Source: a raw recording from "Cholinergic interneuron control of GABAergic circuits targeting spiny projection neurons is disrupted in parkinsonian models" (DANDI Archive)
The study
The authors ask how striatal cholinergic interneurons, which release acetylcholine, control GABAergic circuits targeting spiny projection neurons, and compare healthy mice with Parkinson's disease models.

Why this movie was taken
It is one of many repeated trials imaging electrically evoked acetylcholine release in control and model mice. This is a control male C57BL/6 mouse (mouse 3, slice 1, field 1, trial 3). Striatum in a live 280 µm sagittal slice is imaged by two-photon microscopy (920 nm) with GRAB-ACh3.0, a membrane sensor that brightens on binding extracellular acetylcholine. No drug is named for this trial. One electrical pulse, from a bipolar electrode outside the field, is logged at 4.95 s. Left: fluorescence, fixed contrast. Right: dF/F against the 3 s before the pulse, -20% (black) to +150% (white). The field is a 50 µm disc; displayed pixels are 0.13 µm; black corners and central dot are unscanned. The clip covers 0 to 12.28 s (240 frames, about 51 ms each), the start of a 1553-frame recording. Frames are smoothed in time (three frames) and space (more on the right); fine flicker is photon noise. Motion and bleaching are uncorrected. The clip was not chosen for its content and may be uneventful.

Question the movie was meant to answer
Does extracellular acetylcholine signal change around a single electrical pulse, and if so when, where and for how long?

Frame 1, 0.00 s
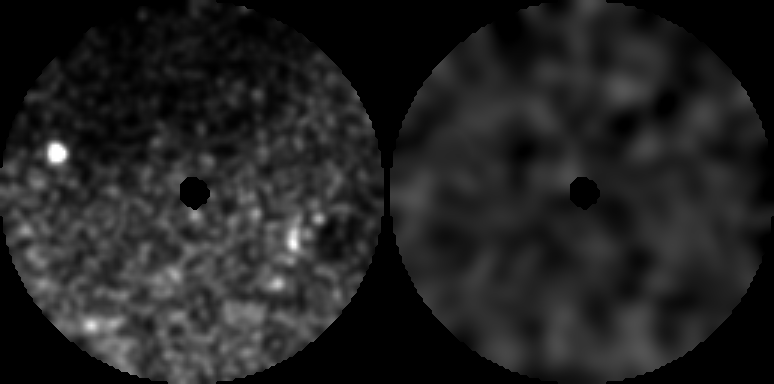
Striatal neuropil sits here at its pre-stimulus baseline, almost five seconds before the pulse. Cholinergic interneurons are only a few percent of striatal neurons, but their dense axonal arbors reach nearly everywhere. In other slice work many fire spontaneously, and acetylcholinesterase quickly hydrolyses what they release, so extracellular acetylcholine reflects a balance of release and breakdown. It acts through muscarinic receptors on spiny projection neurons and terminals, and nicotinic receptors on dopamine axons and some GABAergic interneurons.

GRAB-ACh3.0, built on a muscarinic receptor, reports acetylcholine at the membranes carrying it, not the release sites themselves. The pulse should excite cholinergic axons directly and perhaps recruit cells through other inputs, testing how much transmitter escapes and how fast it clears. Sensor unbinding will also shape the decay.

Sensor-bearing membranes form a fine-grained mesh across most of the field, probably dendrites, axons and glial processes too small to resolve. A dim zone along one side probably holds less sensor, perhaps a myelinated fibre bundle, and a small round void may be an unlabelled cell body or capillary. The few bright spots could be sensor aggregates or autofluorescence. dF/F averages about 6% above its later reference level under noise-like mottling, so the tissue starts slightly brighter than just before the pulse, but no acetylcholine transient is evident; being relative, dF/F cannot reveal the absolute resting level.

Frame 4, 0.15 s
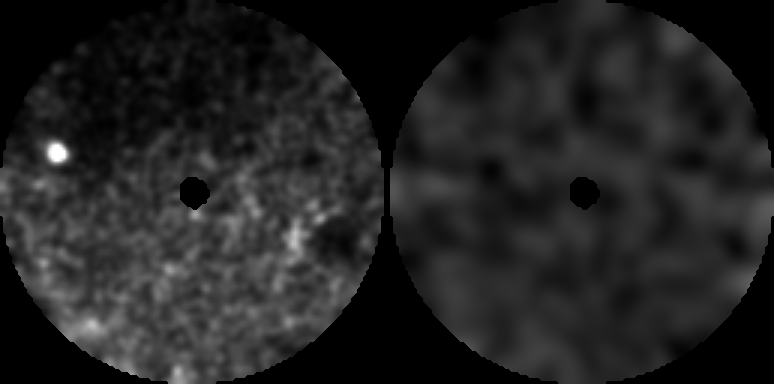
The striatal neuropil stays at its resting level over these 150 ms, with no acetylcholine transient visible in any part of the field. Faint lighter and darker patches of dF/F shift between successive frames without growing or spreading, and they are most obvious over the sensor-poor zone, where few photons make the ratio noisy. A release event large enough for GRAB-ACh3.0 to report should instead brighten connected neuropil and fade over several frames as transmitter is hydrolysed and the sensor unbinds.

Cholinergic axons may still be releasing acetylcholine at this stage: spontaneous firing that is unsynchronised across many overlapping arbors would probably give a nearly steady background, and small local releases could be lost in the noise. The sensor-bearing mesh, the dim zone, the round void and the bright spots keep their places, so the tissue is holding still and offers a stable reference for the pulse.

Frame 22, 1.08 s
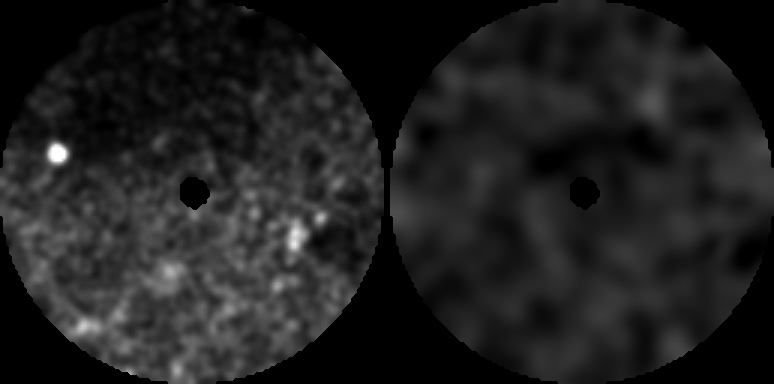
The striatal neuropil shows no release event standing out from the noise in the first second, but its sensor signal sinks slowly, from about 6% to about 3% above the reference level. Small patches of raised or lowered dF/F appear beside the sensor-poor zone and near the round void. The strongest, about 40% beside the sensor-poor zone at 0.31 s, lasts only two or three frames in dim tissue and does not spread into neighbouring neuropil, so photon noise is likelier than local release.

A slow, shared fall with no step is probably sensor bleaching under the scanning laser, though a gradual drop in tonic acetylcholine would look the same. In other slice work cholinergic interneurons fire irregularly at about 3 to 10 spikes per second (PMC8878708), so some spikes would be expected within this second if the local cells are active. Their arbors probably fire out of step, each adding too little acetylcholine for GRAB-ACh3.0 to resolve before acetylcholinesterase removes it; silent cells would look the same. What is missing is any synchronous discharge large enough to lift the whole field, which is what the pulse may impose.

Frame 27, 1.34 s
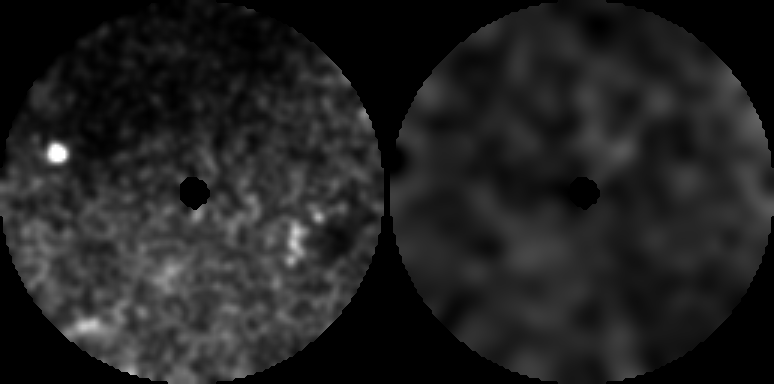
The striatal neuropil shows no visible release event over these 260 ms. A slightly raised patch of dF/F builds near the edge of the sensor-poor zone over the last two or three frames, at the spot that flickered up near 0.3 s. It is weaker than that earlier flicker, and dim tissue gives noisy ratios, so the recurrence alone does not make it a local acetylcholine transient. Neighbouring frames also share data through the temporal smoothing, so brief persistence is expected.

The dF/F reference comes from roughly 1.95 to 4.95 s, and the neuropil still sits about 3 to 4% above it. Its slow decline since the first frames is therefore a real drift, most simply bleaching, on which release and hydrolysis are probably near balance. Unsynchronised firing and silence of the local cholinergic interneurons both remain compatible with this.

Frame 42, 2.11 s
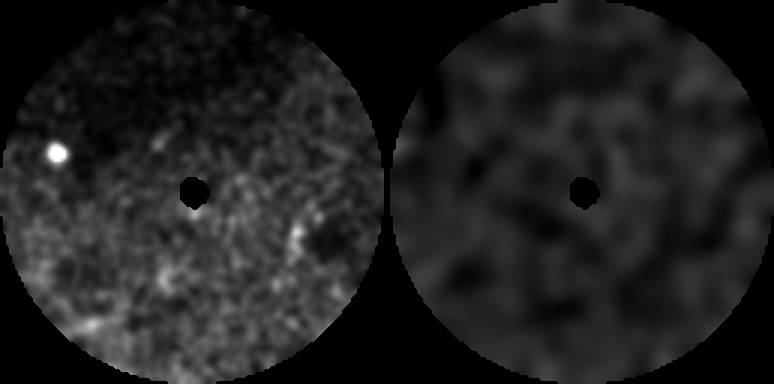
The striatal neuropil continues at its resting acetylcholine level over these 0.8 s, with no release event above the noise. The slightly raised patch near the edge of the sensor-poor zone faded within about 250 ms without spreading, and similar weak patches then came and went elsewhere, so it was most likely photon noise. A very small, brief local release cannot be excluded.

Since about 1.95 s the tissue has been inside the reference window itself, so an average dF/F near zero is now partly built in and says less about drift. A brief synchronous discharge of cholinergic axons should still stand out against that 3 s average, and none does. Any ongoing release is therefore probably desynchronised and matched by hydrolysis.

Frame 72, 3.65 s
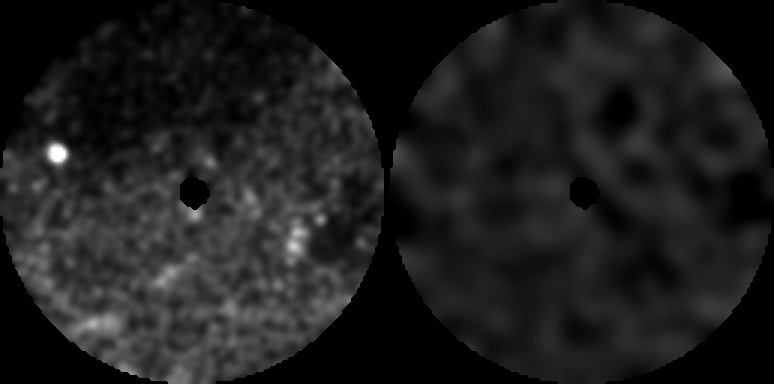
The striatal neuropil shows no release event over these 1.5 s, only a continued slow fall of its sensor signal, from about 2 to 3% above the reference to about 1% below it. The strongest local rise is a small dF/F spot near the sensor-poor zone at about 3.1 s, which is gone by the next sampled moment. A release event would be expected to leave a fading trace as bound acetylcholine leaves GRAB-ACh3.0, so photon noise is more likely.

Dark patches, including those near the round void and the sensor-poor zone now, are scattered and short-lived. A shared pause in cholinergic firing might instead lower the signal abruptly across the sensor-rich neuropil and then let it recover, if tonic release is high enough for the sensor to report. The fall seen here is gradual, began in the first second and has not reversed, so bleaching explains it better than a pause. The local arbors show no sign of acting in unison before the pulse, still about 1.3 s away.

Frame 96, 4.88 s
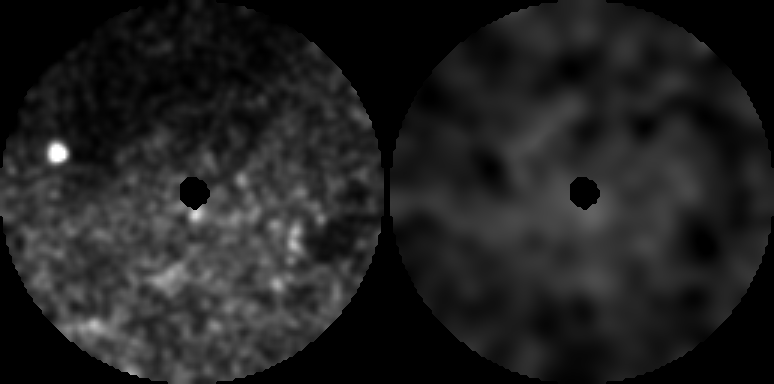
The neuropil stays at its resting acetylcholine level until at least 4.68 s. By 4.88 s the sensor-bearing membranes seem to begin a shared rise: a weak lift in dF/F joins much of the central neuropil, with little change toward the rim. It is broader and more continuous than the earlier scattered flicker, so it may be the leading edge of acetylcholine release.

The rise appears about 70 ms before the logged pulse, but three-frame smoothing probably mixes in the next frame, which spans 4.95 s. If so, the pulse has excited cholinergic axons and GRAB-ACh3.0 is starting to bind their transmitter. The central emphasis need not mark a release site; if the disc is scanned as an inward spiral, its centre would be sampled last, after the pulse. A spontaneous synchronous discharge or a small focus shift could look similar. A strong, field-wide rise in the next frames would favour evoked release.

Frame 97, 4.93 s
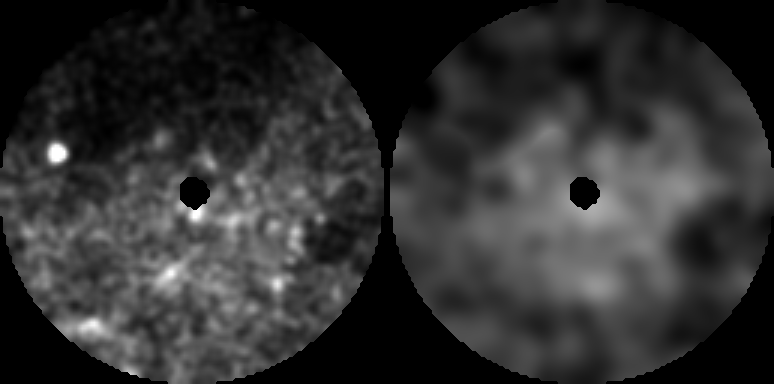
Cholinergic axons across the field are now probably releasing acetylcholine together, driven by the pulse. Within one frame, the weak lift in the neuropil has become a strong, joined rise, with dF/F at roughly 50 to 60% over much of the central neuropil and higher in places; the fluorescence itself brightens too. This frame contains the logged pulse, so the early hint at 4.88 s is best read as smoothing spillover. The bright spots hold their places, which makes a focus shift less likely.

So fast and broad a rise, with no front travelling from one site, fits near-simultaneous release from many overlapping arbors, probably by direct axon excitation, outpacing acetylcholinesterase. Recruitment through other inputs remains possible. The sensor-poor zone and round void respond least, perhaps because background dominates where few membranes carry GRAB-ACh3.0, so transmitter may still be present there. The weaker rim may reflect scan order, so a local hotspot cannot yet be claimed.

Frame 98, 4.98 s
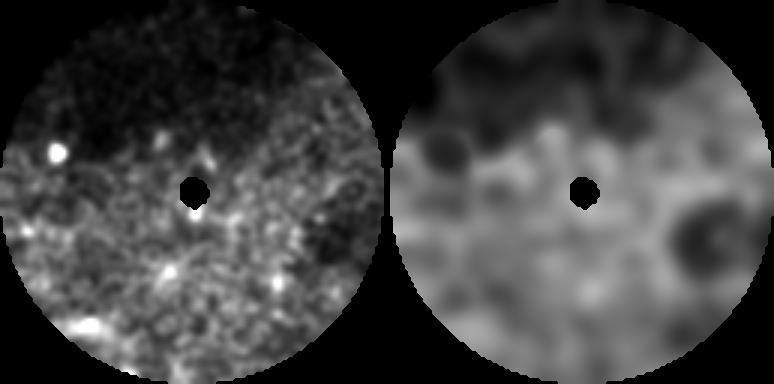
Acetylcholine is now raised throughout the sensor-rich neuropil, as expected if the pulse fired many cholinergic arbors almost together and release is still outpacing hydrolysis. Within one frame, mean dF/F has roughly doubled to about 60%, ranging from about 45 to 85%. The rim has climbed steeply, to about 55%, but still trails the centre at about 70%. The earlier central emphasis therefore probably reflected scan timing and smoothing rather than a local source. Some of this step is also smoothing, as more post-pulse frames enter the average, so the true rise was probably faster than it looks.

The sensor-poor zone and the round void now have sharp outlines. Both respond weakly rather than not at all, and dF/F damps dim tissue, so they probably hold few working sensors; acetylcholine need not be absent there. The isolated bright spot at the edge of the sensor-poor zone barely responds, and neither does the bright clump bordering the void, so both are probably autofluorescent material or non-functional sensor. The bright patch near the rim, away from the void, does brighten, by about 80%, so it carries working GRAB-ACh3.0. This selective response argues against a general brightness or focus artefact.

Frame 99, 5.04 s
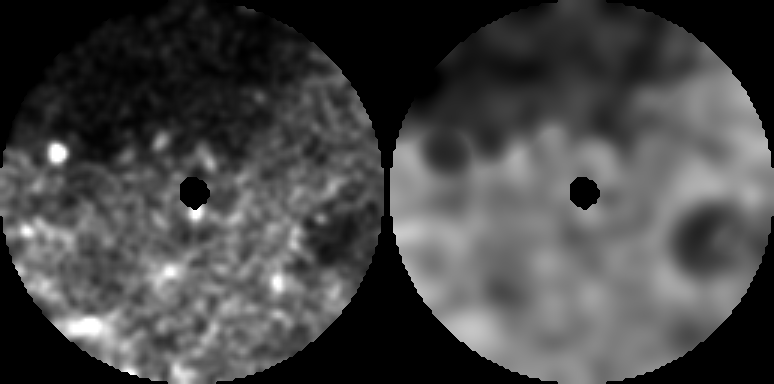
The acetylcholine signal is at its peak for the field as a whole, about 90 ms after the pulse, with mean dF/F near 66%. The turn has already begun where the scan arrives last: the centre has slipped from about 72 to 59% while the rim has climbed from about 56 to 70%. That exchange is far larger than the flicker in these averages and fits an inward scan, so the brief plateau is mostly rim and centre being sampled at different moments. The single volley of release is probably over, with acetylcholinesterase already removing free transmitter. Acetylcholine still bound to the sensor may hold the signal up; a short tail of release could look the same.

The responding neuropil forms a bright surround around the round void, brighter than the field average. The unresponsive profile is about 11 µm across, larger than the roughly 6 µm dark core, because the bright clump beside the core also fails to respond. One cell body with a dark nucleus and autofluorescent lysosomes would fit; in mouse cortex such autofluorescence occurs in glia and vessel endothelium (PMC10067636), so cell type and a capillary both stay open. Acetylcholine reaches membranes right beside this profile. The sensor-poor zone still responds little.

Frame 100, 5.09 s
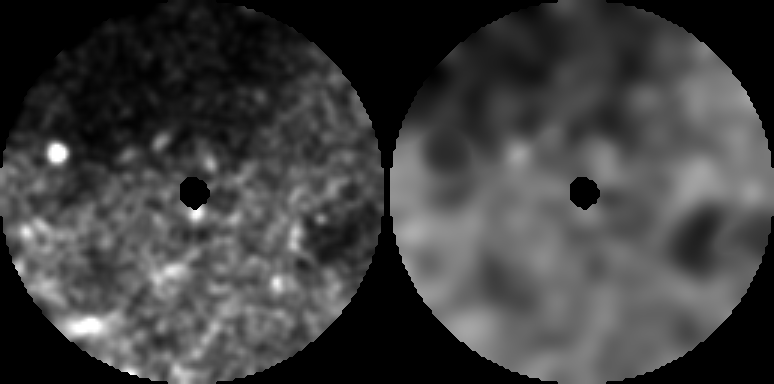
Acetylcholine signalling has turned from its peak into decline, about 140 ms after the pulse. Mean dF/F falls from about 66% to about 54%, with most sensor-rich neuropil now between about 40 and 70%. Because the drop is shared rather than confined to one spot, it looks like a real decay beyond local flicker, with clearance and sensor unbinding now outpacing any remaining release.

Acetylcholinesterase is probably hydrolysing transmitter throughout the neuropil, with no sign of a retreat toward one source. In other striatal slices, a compound that inhibits this enzyme prolonged GRAB-ACh3.0 signals evoked by single pulses without changing their peak (PMC13449880), so hydrolysis probably helps set the pace here. The prompt fall argues against strong prolonged release, though one frame cannot set a time constant. The rim stays higher than the centre; an inward scan would sample it earlier in the decay, just as it made the centre lead during the rise. The round void and sensor-poor zone remain weak.

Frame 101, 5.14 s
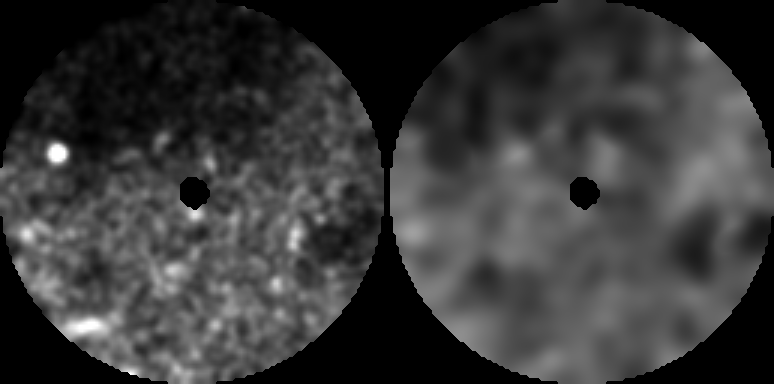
Acetylcholine signalling keeps falling across the whole responding neuropil, now about 190 ms after the pulse. Mean dF/F has slipped from about 54% to about 41%, and the fluorescence dims with it, so the second consecutive drop confirms a real decay. The signal is now a little above 60% of its peak, about 100 ms after that peak, although smoothing blurs the exact timing.

Hydrolysis by acetylcholinesterase probably keeps free transmitter low, leaving sensor unbinding to set some of the pace; the true extracellular pulse may therefore be briefer than this trace. No second rise appears, so there is no sign of a delayed volley from recruited inputs. The rim still exceeds the centre, as scan order would predict. A darker patch within the neuropil has deepened where the fluorescence is also dim, probably a sensor-poor profile or noise rather than a site of faster clearance.

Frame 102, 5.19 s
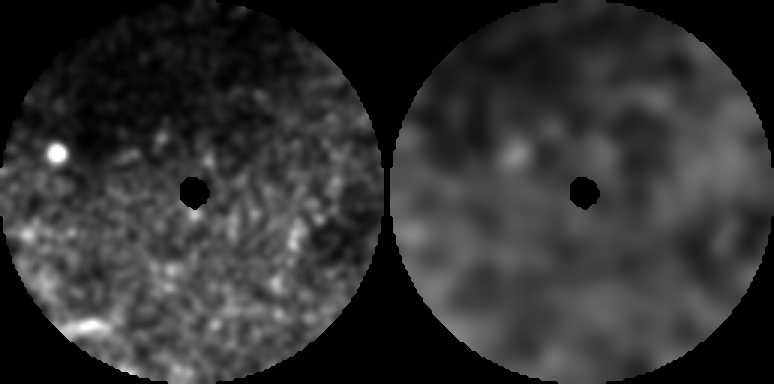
Extracellular acetylcholine signalling keeps subsiding about 240 ms after the pulse, but the decline is beginning to slow. Mean dF/F across the sensor-rich neuropil slips from about 41% to about 31%, just under half its peak and a slightly smaller step than the two before it. Shrinking steps fit an exponential-like relaxation after one brief release, with acetylcholinesterase removing free transmitter and GRAB-ACh3.0 gradually unbinding; a weak tail of release could also slow the fall, and the trace cannot separate them.

The signal remains above baseline almost everywhere it rose, so the field is recovering together rather than shrinking toward a source. The rim still sits above the centre, as scan order predicts. One small spot at the edge of the sensor-poor zone has barely fallen, at about 70% or twice its surroundings, and it has stood out for several frames, longer than the smoothing alone would carry one noisy frame. Slower local clearance or slower sensor unbinding is possible there, but few photons come from that dim tissue. The lighter fleck inside the round void is probably noise.

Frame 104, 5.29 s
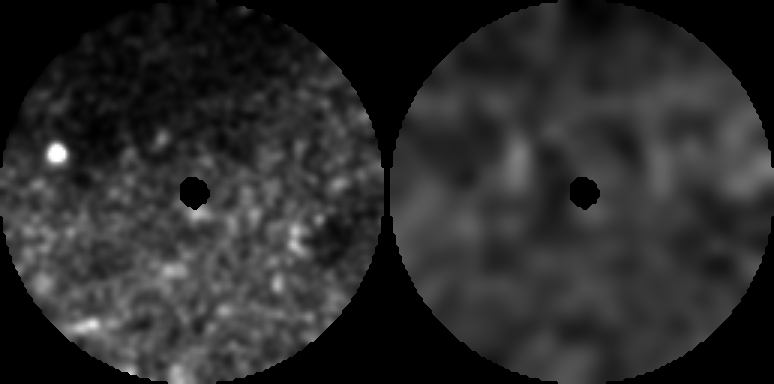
Acetylcholine signalling continues to relax toward rest across the responding neuropil, about 340 ms after the pulse. Mean dF/F drops over two frames from about 31% to about 18%, still above baseline in much of the field. This slower late decline supports one brief release followed by clearance. Acetylcholinesterase has probably removed most free transmitter, leaving GRAB-ACh3.0 unbinding as a main contributor, though a low tail of release would look similar.

Most of the remaining signal is breaking into uneven patches, as photon noise now rivals the shrinking response. The small raised spot at the edge of the sensor-poor zone is different: it still holds about 60 to 70% at the same place while its surroundings have fallen to a third or less of that. It has lasted too many frames for one noisy frame to feed it through smoothing, so acetylcholine may linger there, or its membranes may release it slowly; a dim site in one trial cannot decide. The patch that stays higher near the rim beside the round void is weaker and less certain. No second rise suggests a delayed cholinergic volley.

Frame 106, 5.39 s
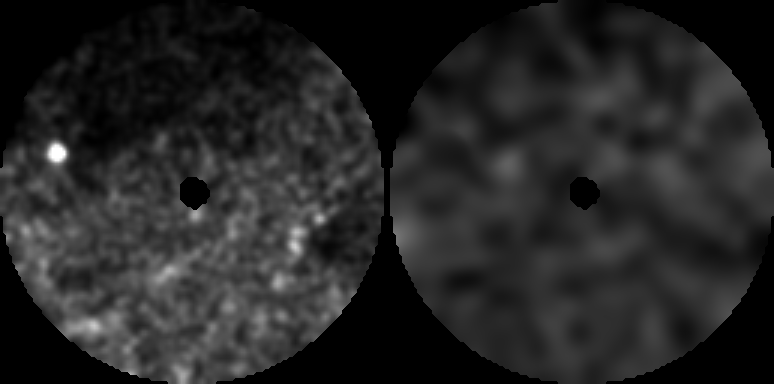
Acetylcholine signalling is now close to its resting level, about 440 ms after the pulse. dF/F in the sensor-rich neuropil eases from roughly 10 to 30% to about 0 to 20%, and the mottling is now nearly as large as the remaining response. The rim patch beside the round void, which had stayed higher, fades towards its surroundings. The raised spot at the edge of the sensor-poor zone drops steeply too, to under half its earlier value, so any slower local clearance there lagged the field by only a few hundred milliseconds.

The cholinergic arbors show no second volley, so one brief release still explains the response best. Most free acetylcholine has probably been hydrolysed, leaving a small remainder of sensor unbinding or a weak release tail. Dark patches appear near the void and elsewhere, but they are scattered and do not form a shared dip below baseline. A pause in cholinergic firing after the pulse, described in other striatal work, therefore cannot be claimed here, and the fading sensor signal could hide a small one.

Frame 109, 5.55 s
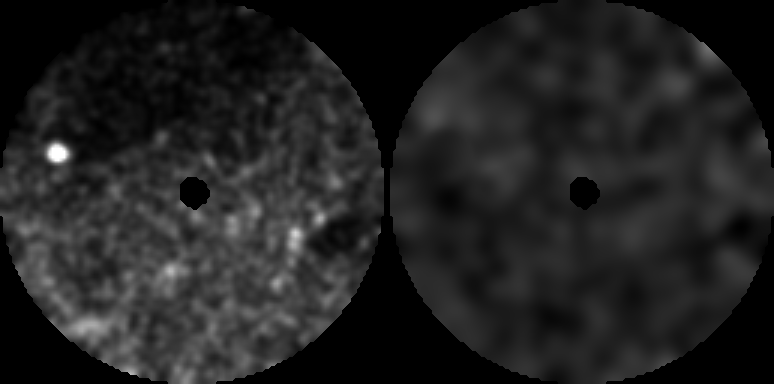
The striatal neuropil is essentially back at its resting acetylcholine level by about 600 ms after the pulse. dF/F slips from roughly 0 to 20% to within about 10% of baseline, with the mottling now as large as any remaining response. This last step is small and shared across the sensor-rich neuropil, as expected for the tail of one brief release whose transmitter has been hydrolysed and whose sensor has mostly unbound.

The raised spot at the edge of the sensor-poor zone fades over several frames to a level no longer distinct from noise. A gradual fade fits a slower local decay somewhat better than a single noisy frame, but one trial cannot establish it. The darker patches, including one in the neuropil below that zone, are local and changeable. No field-wide dip below baseline has appeared, so a post-pulse pause in cholinergic firing is still unsupported, though a small one could be hidden in this noise or follow later.

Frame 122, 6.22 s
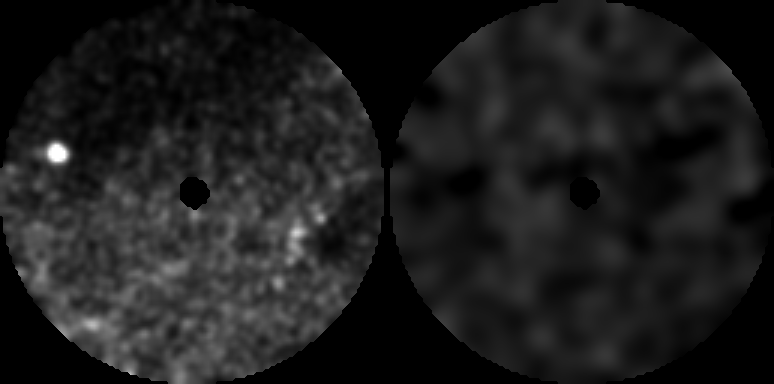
The striatal neuropil settles at its resting acetylcholine level from about 0.6 to 1.3 s after the pulse. The last remnant of the response goes early: mean dF/F eases from about +2% at 5.55 s to about -2%, the level it held just before the pulse, under shifting mottling. No second rise appears, so the pulse left no visible prolonged release or late cholinergic volley, and hydrolysis and sensor unbinding are probably almost complete.

In other slices, cholinergic interneurons driven to fire one spike waited about 0.6 s before the next, and up to about 1 s after a short burst (PMC12187130). Such a pause would fall mostly under the decay already seen and end in this interval. Several patches fall below baseline, including one between the round void and the sensor-poor zone, but they do not merge into a sustained field-wide dip, and the average does not undershoot its pre-pulse level. A pause therefore remains unproven: a small drop could hide in the decaying signal or bleaching, and low tonic acetylcholine would leave the sensor little to lose.

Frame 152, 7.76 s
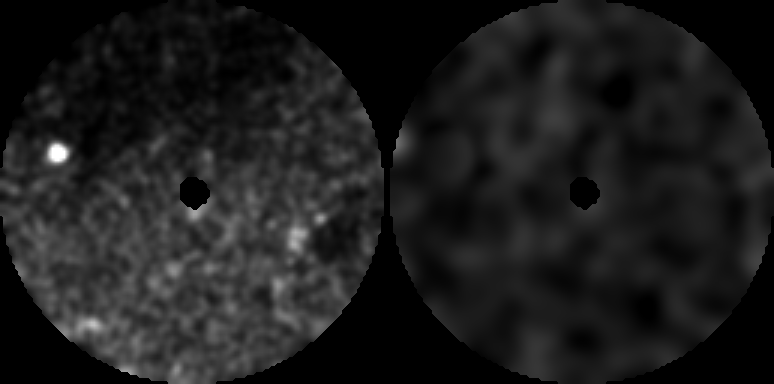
The striatal neuropil remains at its resting acetylcholine level from about 1.3 to 2.8 s after the pulse, with no late cholinergic volley or spontaneous field-wide release visible. Mean dF/F sits about 3% below the reference under shifting mottling, in line with the slow decline already under way before the pulse, so the evoked signal has not left a lasting elevation. Hydrolysis and sensor unbinding have probably returned GRAB-ACh3.0 to its pre-pulse balance, and bleaching probably accounts for the small offset.

Dark patches appear several times between the sensor-poor zone and the round void, but their centres move, and the region averaged over the interval is no darker than the rest of the field. They lie where sensor signal is weak, so noise is likelier than a local fall in acetylcholine. The sensor-rich neuropil shows no abrupt shared dip and later rebound, so a pause in cholinergic firing remains unproven.

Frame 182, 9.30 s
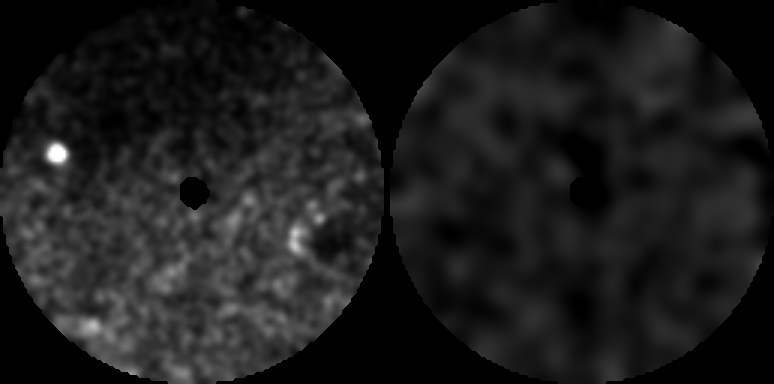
The striatal neuropil stays at its resting acetylcholine level from about 2.8 to 4.3 s after the pulse. Mean dF/F holds about 3 to 4% below the reference, where slow bleaching would be expected to leave it, with no late cholinergic volley and no spontaneous field-wide release. This extends the quiet stretch after the response to well over three seconds, so a single volley seems to leave no visible after-effect on extracellular acetylcholine. Ongoing release, if any, is probably again desynchronised and balanced by acetylcholinesterase, though silent arbors would look the same.

The dark patches fall at different sites from one sampled moment to the next, including several beside the unscanned centre, and none lasts or spreads, which favours noise over a local fall in acetylcholine. The round void looks a little crisper beside its bright clump, but it has not moved; photon noise or a very small focus change could explain that.

